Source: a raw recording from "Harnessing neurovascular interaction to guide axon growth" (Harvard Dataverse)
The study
The authors grow microvessels from human brain endothelial cells (hCMEC/D3, unlabelled) and GFP-labelled human brain vascular pericytes in collagen/hyaluronan hydrogels, and ask whether such vessels can direct axon growth. No neurons or axons are described in this assay.

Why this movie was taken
It is one of several stage positions recorded for the barrier assay, in which 4-kDa FITC-dextran is perfused through the gel, outside the vessels, with or without thrombin. The file name gives a high-hyaluronan gel, static (read as grown without flow), and names no thrombin; culture day 5 is from the paper. Cells and dye are inferred from the paper. Grey is 488 nm fluorescence: GFP (bright cells) and dextran (diffuse) share one channel, and dye-excluding cells or lumens look dark. Single confocal plane, 39 frames 92.7 s apart, 0 to 58.7 min, 0.82 µm per pixel. Time 0 is frame 1; perfusion onset and pump rate are unrecorded. Images are smoothed, shrunk from 1024 to 768 pixels, and shown at one fixed contrast, gamma 0.7. They are not registered, so gel or focus drift can shift cells or take them out of the plane. The field need not contain a lumen and may overlap others from the same device.

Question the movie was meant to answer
How is dextran fluorescence distributed in the gel and around or inside cellular structures over time?

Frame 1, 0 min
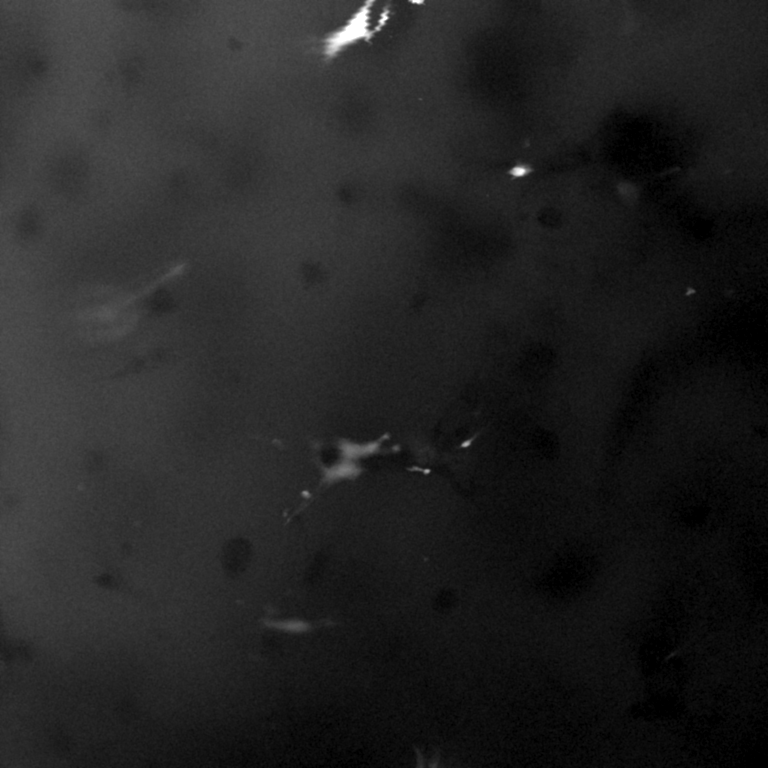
The system is a young engineered brain microvessel bed: unlabelled endothelial cells that can assemble into tubes, and GFP-labelled pericytes that normally extend processes along those tubes and help stabilise them, all in a collagen/hyaluronan gel. Dextran of 4 kDa is small enough to diffuse through the hydrated matrix, while intact plasma membranes keep it out. Junctions between endothelial cells should slow its entry into any closed lumen, so perfusing it outside the vessels tests the barrier from the gel side.

Dye has probably already entered, because the matrix carries a diffuse signal that falls from one side of the field to the other and outlines many rounded, cell-sized dark bodies. The slope suggests a front still advancing, though uneven illumination could contribute. The dark bodies are probably unlabelled endothelial cells excluding dextran; the larger, blurred dark areas could be cell clusters, out-of-focus structures or lumens, and one plane cannot separate these. Pericytes are sparse: a branched one near the centre sends out thin, beaded processes and curves around a small dark body, perhaps contacting an endothelial cell. No continuous tube is evident, so dye exclusion here does not yet demonstrate a vessel barrier.

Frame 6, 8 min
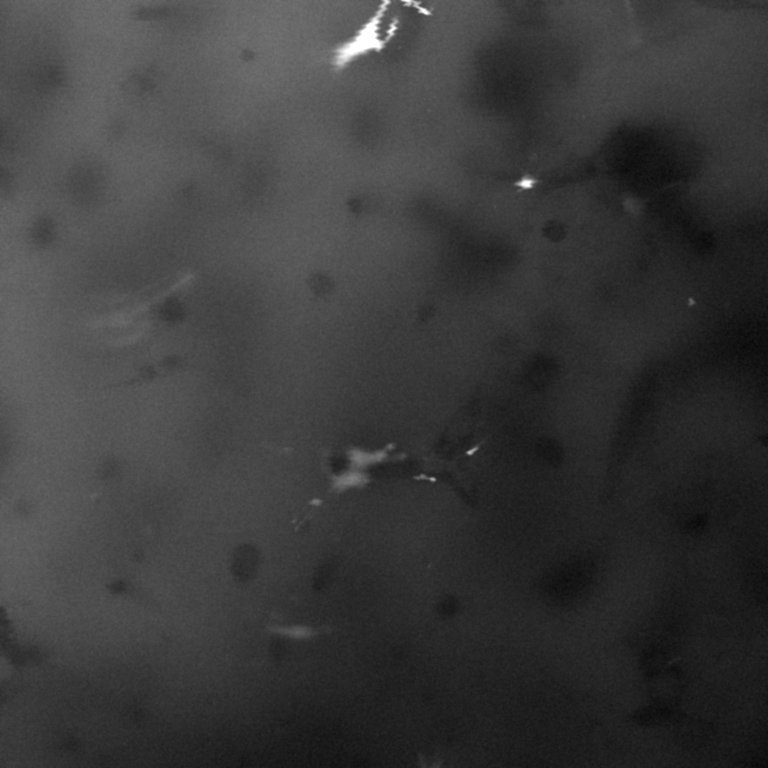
Dextran is still entering the gel: the matrix signal rises steadily from frame to frame across the field, roughly doubling, and stays highest on the side where it began. The pericytes do not brighten in step, which argues against a simple gain change and supports the earlier idea of an advancing front. The gradual rise fits diffusion of a 4-kDa tracer over hundreds of micrometres, though slow flow through the gel could add to it.

The small, rounded unlabelled cells remain dark and stand out more clearly, as expected if their membranes exclude dextran. Beside the central pericyte's processes, thin, branching dark outlines are easier to see, probably unlabelled endothelial extensions that the pericyte may be contacting. The larger dark areas and the curved band on the low-dye side also stay darker than the matrix, but with dye still arriving, this cannot yet show a sealed lumen.

Cells move together, but unevenly: those in the dye-rich corner are carried about 14 µm toward the low-dye side, while those in the opposite corner move only about 5 µm. Neighbours keep step, so this is not migration. Stage drift alone would be uniform, so the gel is probably also being strained.

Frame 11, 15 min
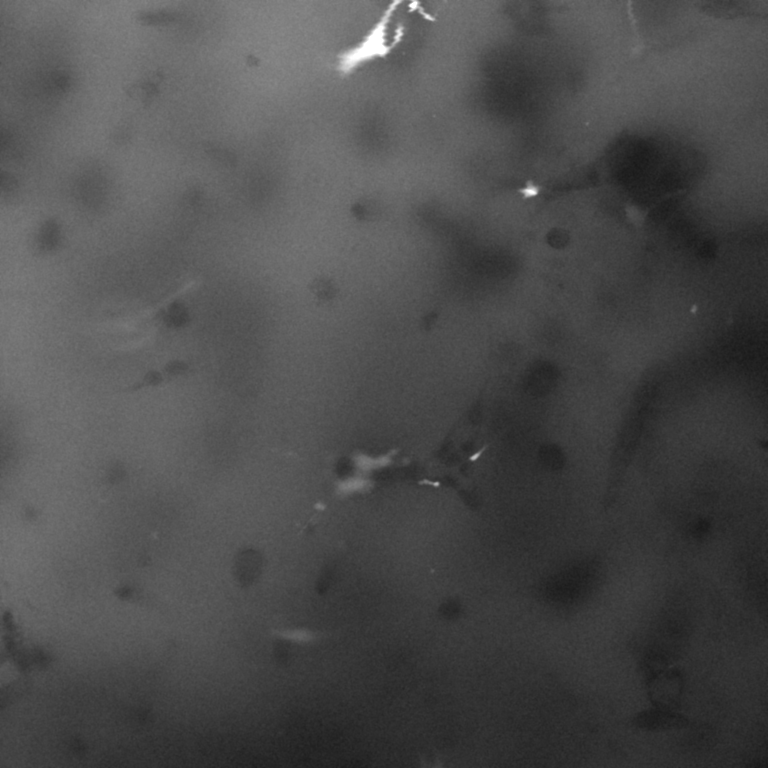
Dextran keeps loading the matrix. The low-dye side has nearly doubled its signal since 8 min, a larger relative gain than on the dye-rich side, so the slope across the field is easing although the gel has not equilibrated. The rise is smooth, with no sudden step, as expected for a small tracer spreading through hydrated collagen/hyaluronan.

The rising dye works as a negative stain for the unlabelled cells. Beside the central pericyte, the dark extensions now resolve into a branched chain of small rounded bodies and thin arms, with bright pericyte fragments lying along it. This is probably an endothelial cord with pericyte contact, though slight focus drift may also have brought it into view. Near the low-dye corner, dark cell material outlines a small loop whose interior is only a little darker than the gel around it. That suggests a matrix-filled gap or an open or leaky space, not a sealed lumen.

The large blurred bodies remain darker than the matrix, but dye above and below the plane could soften their contrast, so exclusion cannot be measured here. Cells go on being carried away from the dye-rich corner, by about 6 µm there and half that in the opposite corner.

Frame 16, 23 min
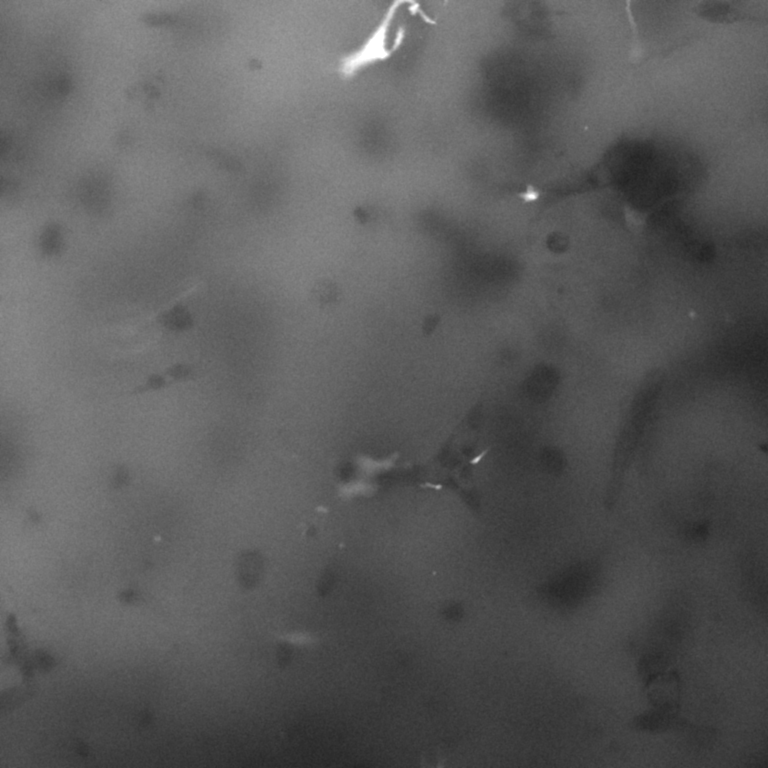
Dextran is still loading the gel, gradually and without a jump. The side far from the source gains nearly half again over these minutes and the dye-rich side less than a fifth, so the slope across the field is flattening, though the matrix remains short of equilibrium. In collagen gel, 4-kDa dextran diffuses only slightly slower than in solution, where it moves at about 135 µm²/s (PMC3842966); at that rate it would need roughly 25 min to spread across a field this wide, so the pace needs no special barrier in the matrix.

The added dye gives the unlabelled cells firmer outlines. Part of the curved band on the low-dye side now resolves into a slender, tapered dark body, probably an elongated endothelial cell or short cord, though slight focus drift may help. The large dark cluster has a clearer edge and an arm reaching a bright pericyte fragment, while a thin GFP-positive process crosses its base, suggesting pericyte contact.

That cluster stays much darker than its surroundings, so dextran has not visibly flooded it. A solid cell mass would look the same as a sealed lumen. The small loop's interior remains only a little darker than the gel around it, giving little sign of exclusion. One rounded body toward the dye-rich side has lost part of its contrast, through dye entry or a shift of focal plane.

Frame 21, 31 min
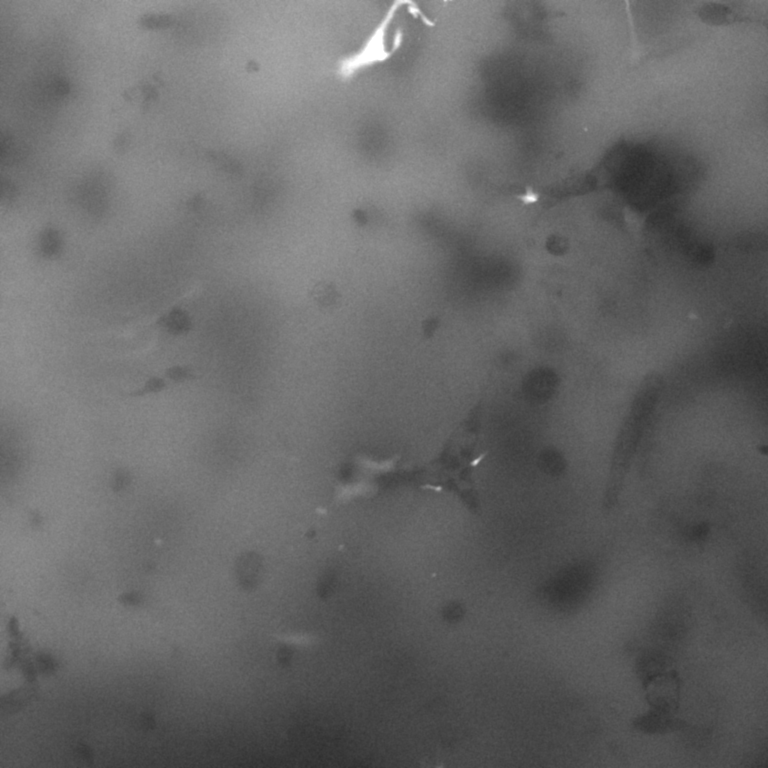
Dextran keeps loading the gel, most noticeably on the low-dye side, where the matrix gains about a third in brightness, as large a step as in the earlier intervals, while the dye-rich side gains much less. The tracer is still spreading down its gradient, which is visibly relaxing but has not equilibrated.

The cellular architecture holds steady. The branched cord, the slender tapered body and the large cluster keep their shapes, and the in-focus pericyte processes neither extend nor retract. The cluster remains clearly darker than the gel, so no flooding is visible, though whether it is solid or hollow is still unresolved. The loop's interior continues to brighten with the surrounding matrix, which favours dye-accessible space over a sealed lumen.

Several small rounded cells now show finer rims and internal texture. One pale body is little darker than the gel inside a thin outline; it could be a damaged cell admitting dextran, but slight focus drift is at least as likely, since the central pericyte's blurred parts fade at the same time.

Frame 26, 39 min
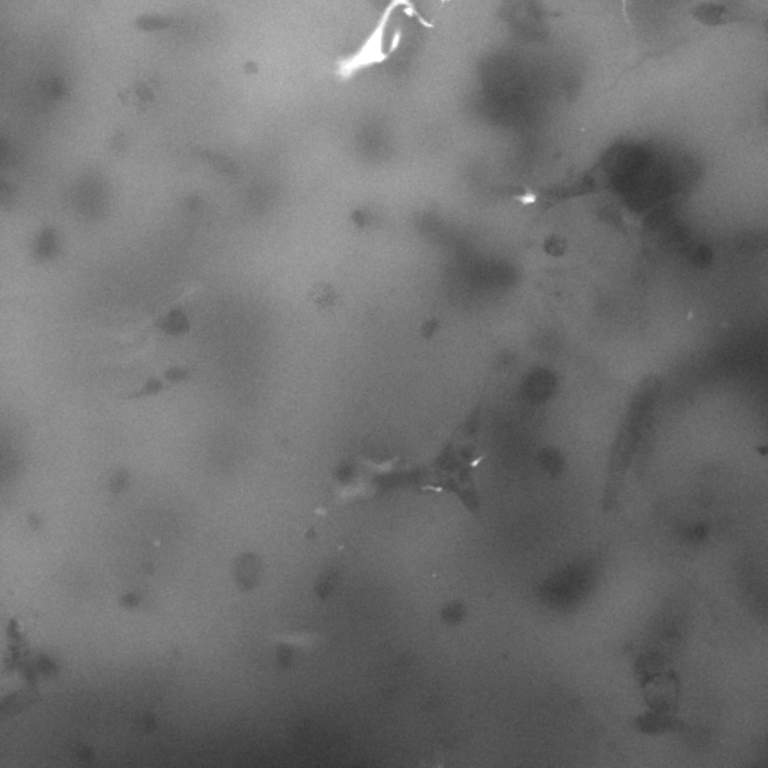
Dextran is still loading the gel. The low-dye side gains a further fifth or more, almost the same step as before, while the dye-rich side slows to less than a tenth. Increments that shrink near the source while the far side keeps filling are what diffusion predicts as the gradient relaxes, though the gel is not yet uniform.

The cluster and slender body stay dark while the gel around them brightens, so neither visibly floods. The small loop's interior still tracks the matrix, again favouring a dye-accessible space.

Pericyte detail changes probably because the plane is drifting, not because processes grow or retract. The blurred GFP patch at the cluster's base fades, leaving a thin process there, and the bulbous end of another GFP-positive process near the field edge fades too. Beyond that end, a thin line darker than the gel becomes clearer, probably an unlabelled cell extension excluding dye. The pale body stays pale but loses its clean rim for patchy, granular contrast. Dye entry into a damaged cell remains possible, but a different slice through the cell explains it as well.

Cells on the dye-rich side, carried away from that corner until about 23 min, have begun to move back toward it.

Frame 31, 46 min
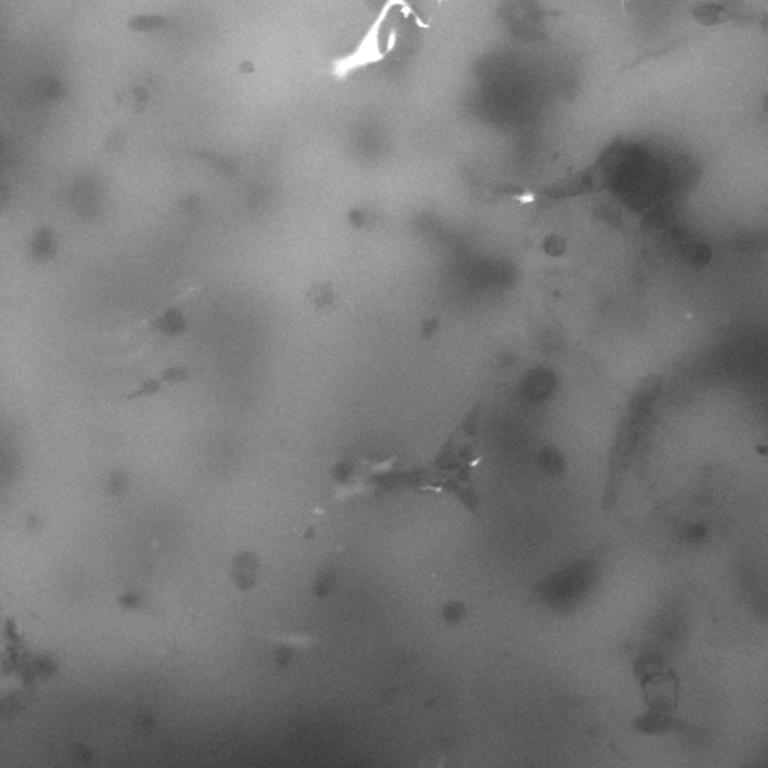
Dextran is still loading the far side of the gel, which gains nearly another fifth over these minutes, while the dye-rich side rises by less than a tenth. The difference between the two sides keeps shrinking, consistent with a diffusion gradient relaxing.

The slender body and large cluster remain darker than the gel. The cluster's signal relative to its surroundings has hardly changed since 31 min, so its rise in step with the gel fits scattered or out-of-focus dye better than flooding. The small loop shows a crisp, thin dark rim, while its interior stays only slightly darker than the matrix. Its cell material therefore encloses dye-accessible space at this plane, but one slice cannot tell an open matrix gap from a leaky lumen.

Cells on the dye-rich side shift outward together by about 3 µm, while those opposite barely move. Such graded, collective displacement is not migration. Sample or stage drift may supply the shared part, and slight swelling, perfusion strain or relaxation of the gel the difference.

The GFP patch at the cluster's base has faded further, probably by leaving focus, but the thin line across the base persists. The pale body remains pale and granular, its dye entry unresolved.

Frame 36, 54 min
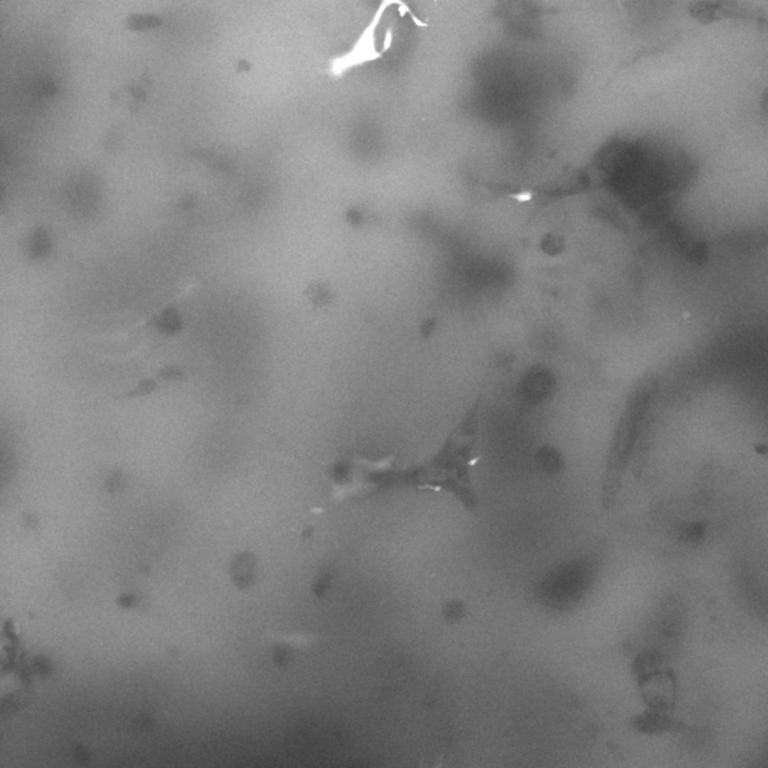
Dextran loading is levelling off, first on the dye-rich side, which gains only a few per cent over these minutes. The low-dye side still gains about a tenth, so the difference across the field narrows further. Diffusion slows this way as its gradient relaxes; uneven illumination or shading by out-of-focus cells could account for part of what remains.

The large cluster and slender body still exclude dye relative to the gel, with no sign of abrupt flooding. The loop's interior remains only slightly darker than the matrix, while its rim has softened.

Cells on the dye-rich side move outward by about 3 µm and those opposite by about half as much, so this is again collective displacement by the gel or stage, not migration. The plane probably samples slightly different depths. A rounded cell beside the cord keeps a faintly paler centre inside a darker margin, as in preceding frames. This could be internal cell structure, and a single slice does not establish a lumen. The thin light line across the cluster's base is still present, giving no sign of pericyte retraction.

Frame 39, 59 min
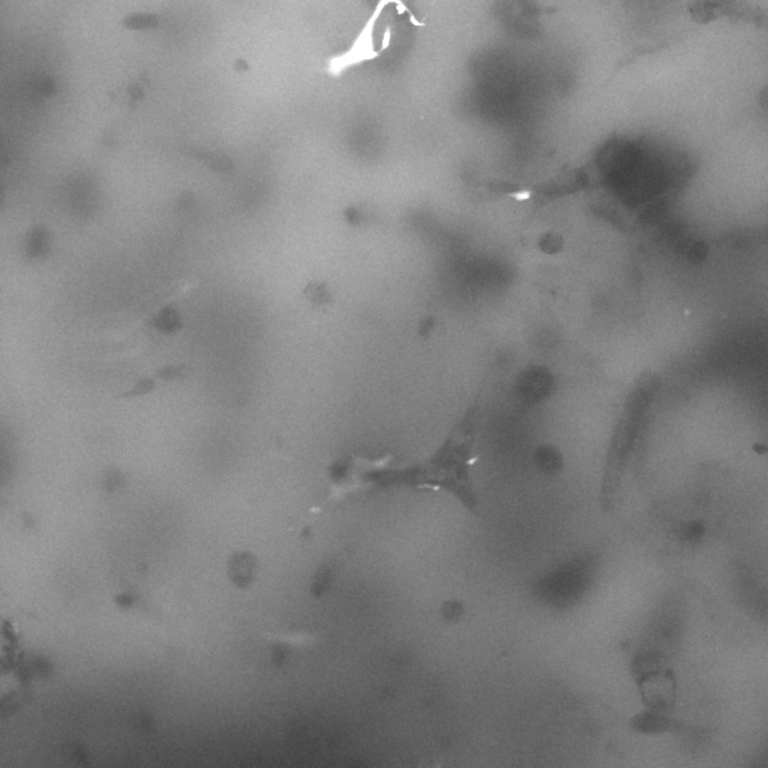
Dextran loading is now close to a plateau: the dye-rich matrix hardly brightens over these last minutes and the low-dye side gains only a few per cent. A shallow slope remains. Because the two sides differed several-fold at the start, most of the original slope was dye and not fixed illumination; a residual gradient, uneven illumination or shading could explain the rest.

The large cluster and slender body remain darker than the gel at the end of the hour, so neither has visibly flooded. The small loop's interior is still only about a tenth darker than the matrix, inside a rim that has sharpened again, so dye probably reaches that space freely.

The rounded cell beside the cord shows mottled texture around a faintly paler centre, which favours internal texture over a lumen. The pale body has regained some contrast since about 39 min, which argues against a damaged cell steadily filling with dye and favours a changed focal slice. Cells on the dye-rich side shift outward by about another 2 µm, continuing the slow collective return.

Overall, this field shows dextran filling the matrix around dye-excluding cells, but no identifiable sealed lumen, so it cannot measure vessel permeability.

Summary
The system is a culture of brain endothelial cells and GFP-labelled pericytes in a collagen/hyaluronan gel, where 4-kDa dextran moves through hydrated matrix and intact membranes exclude it. Dextran was probably already present at 0 min, several-fold stronger on one side. The dye-rich side loaded fastest in the first 15 min and slowed steadily after that; the low-dye side kept gaining at a nearly constant rate until about 46 min. Both were near a plateau by 59 min, when the sides differed by only about a quarter. This fits diffusion down a relaxing gradient: 4-kDa dextran, at about 135 µm²/s in solution and slightly less in collagen gel (PMC3842966), would cross this field in tens of minutes. Perfusion onset is unknown and slow flow may contribute.

The rising dye acted as a negative stain. It revealed unlabelled, probably endothelial, structures: a branched cord with GFP-positive fragments alongside it, a slender tapered body (clearest from 31 min), a large cluster and a small loop. The architecture otherwise held steady; pericyte processes changed mainly as the focal plane shifted, with no convincing extension or retraction. Cells were displaced collectively rather than migrating.

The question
The movie answers this partly. Dextran spread through the matrix, the low-dye side catching up between 0 and 46 min, and a shallow slope remained at 59 min, from a residual gradient, uneven illumination or shading. Many rounded bodies, the slender body and the cluster stayed darker than the gel through 59 min. The cluster held at about a third of the surrounding signal from 31 min on, so no progressive flooding is visible. The loop's interior rose with the surrounding matrix and stayed only 10–20% darker from 8 to 59 min, indicating dye-accessible space at this plane, although dye above or below could contribute.

The movie does not answer whether vessels form a barrier: no sealed lumen can be identified, a solid cell mass would also look dark, and GFP shares the dextran channel.

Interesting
1. The gel may strain, then partly relax. Cells on the dye-rich side moved inward by roughly 20 µm between 0 and 15 min, those in the opposite corner by about 8 µm; from about 31 min all drifted back, the dye-rich side most. Two other positions from the same series also moved 20 µm or more and reversed, so much of this is probably shared stage or sample drift. Only the difference within this field points to strain, perhaps poroelastic. Confidence in the graded displacement is high, in its cause low; embedded beads, recorded flow and dextran-free perfusion would test it.

2. One rounded body looked dark early, was palest from about 23 to 39 min, then regained some contrast by 59 min. A damaged cell admitting dextran should not darken again relative to the gel, so a changing focal slice is more likely. Confidence in damage is low; z-stacks with a far-red viability dye and a separately coloured dextran would test it.

3. The small loop has a thin dark rim around dye-accessible space. It may be a leaky or open-ended lumen, or cells bordering a matrix gap. Confidence in the rim is high, in a lumen low. Z-stacks with endothelial junction, apical and basement-membrane markers would distinguish these, and a second tracer delivered inside any connected vessel would test continuity.

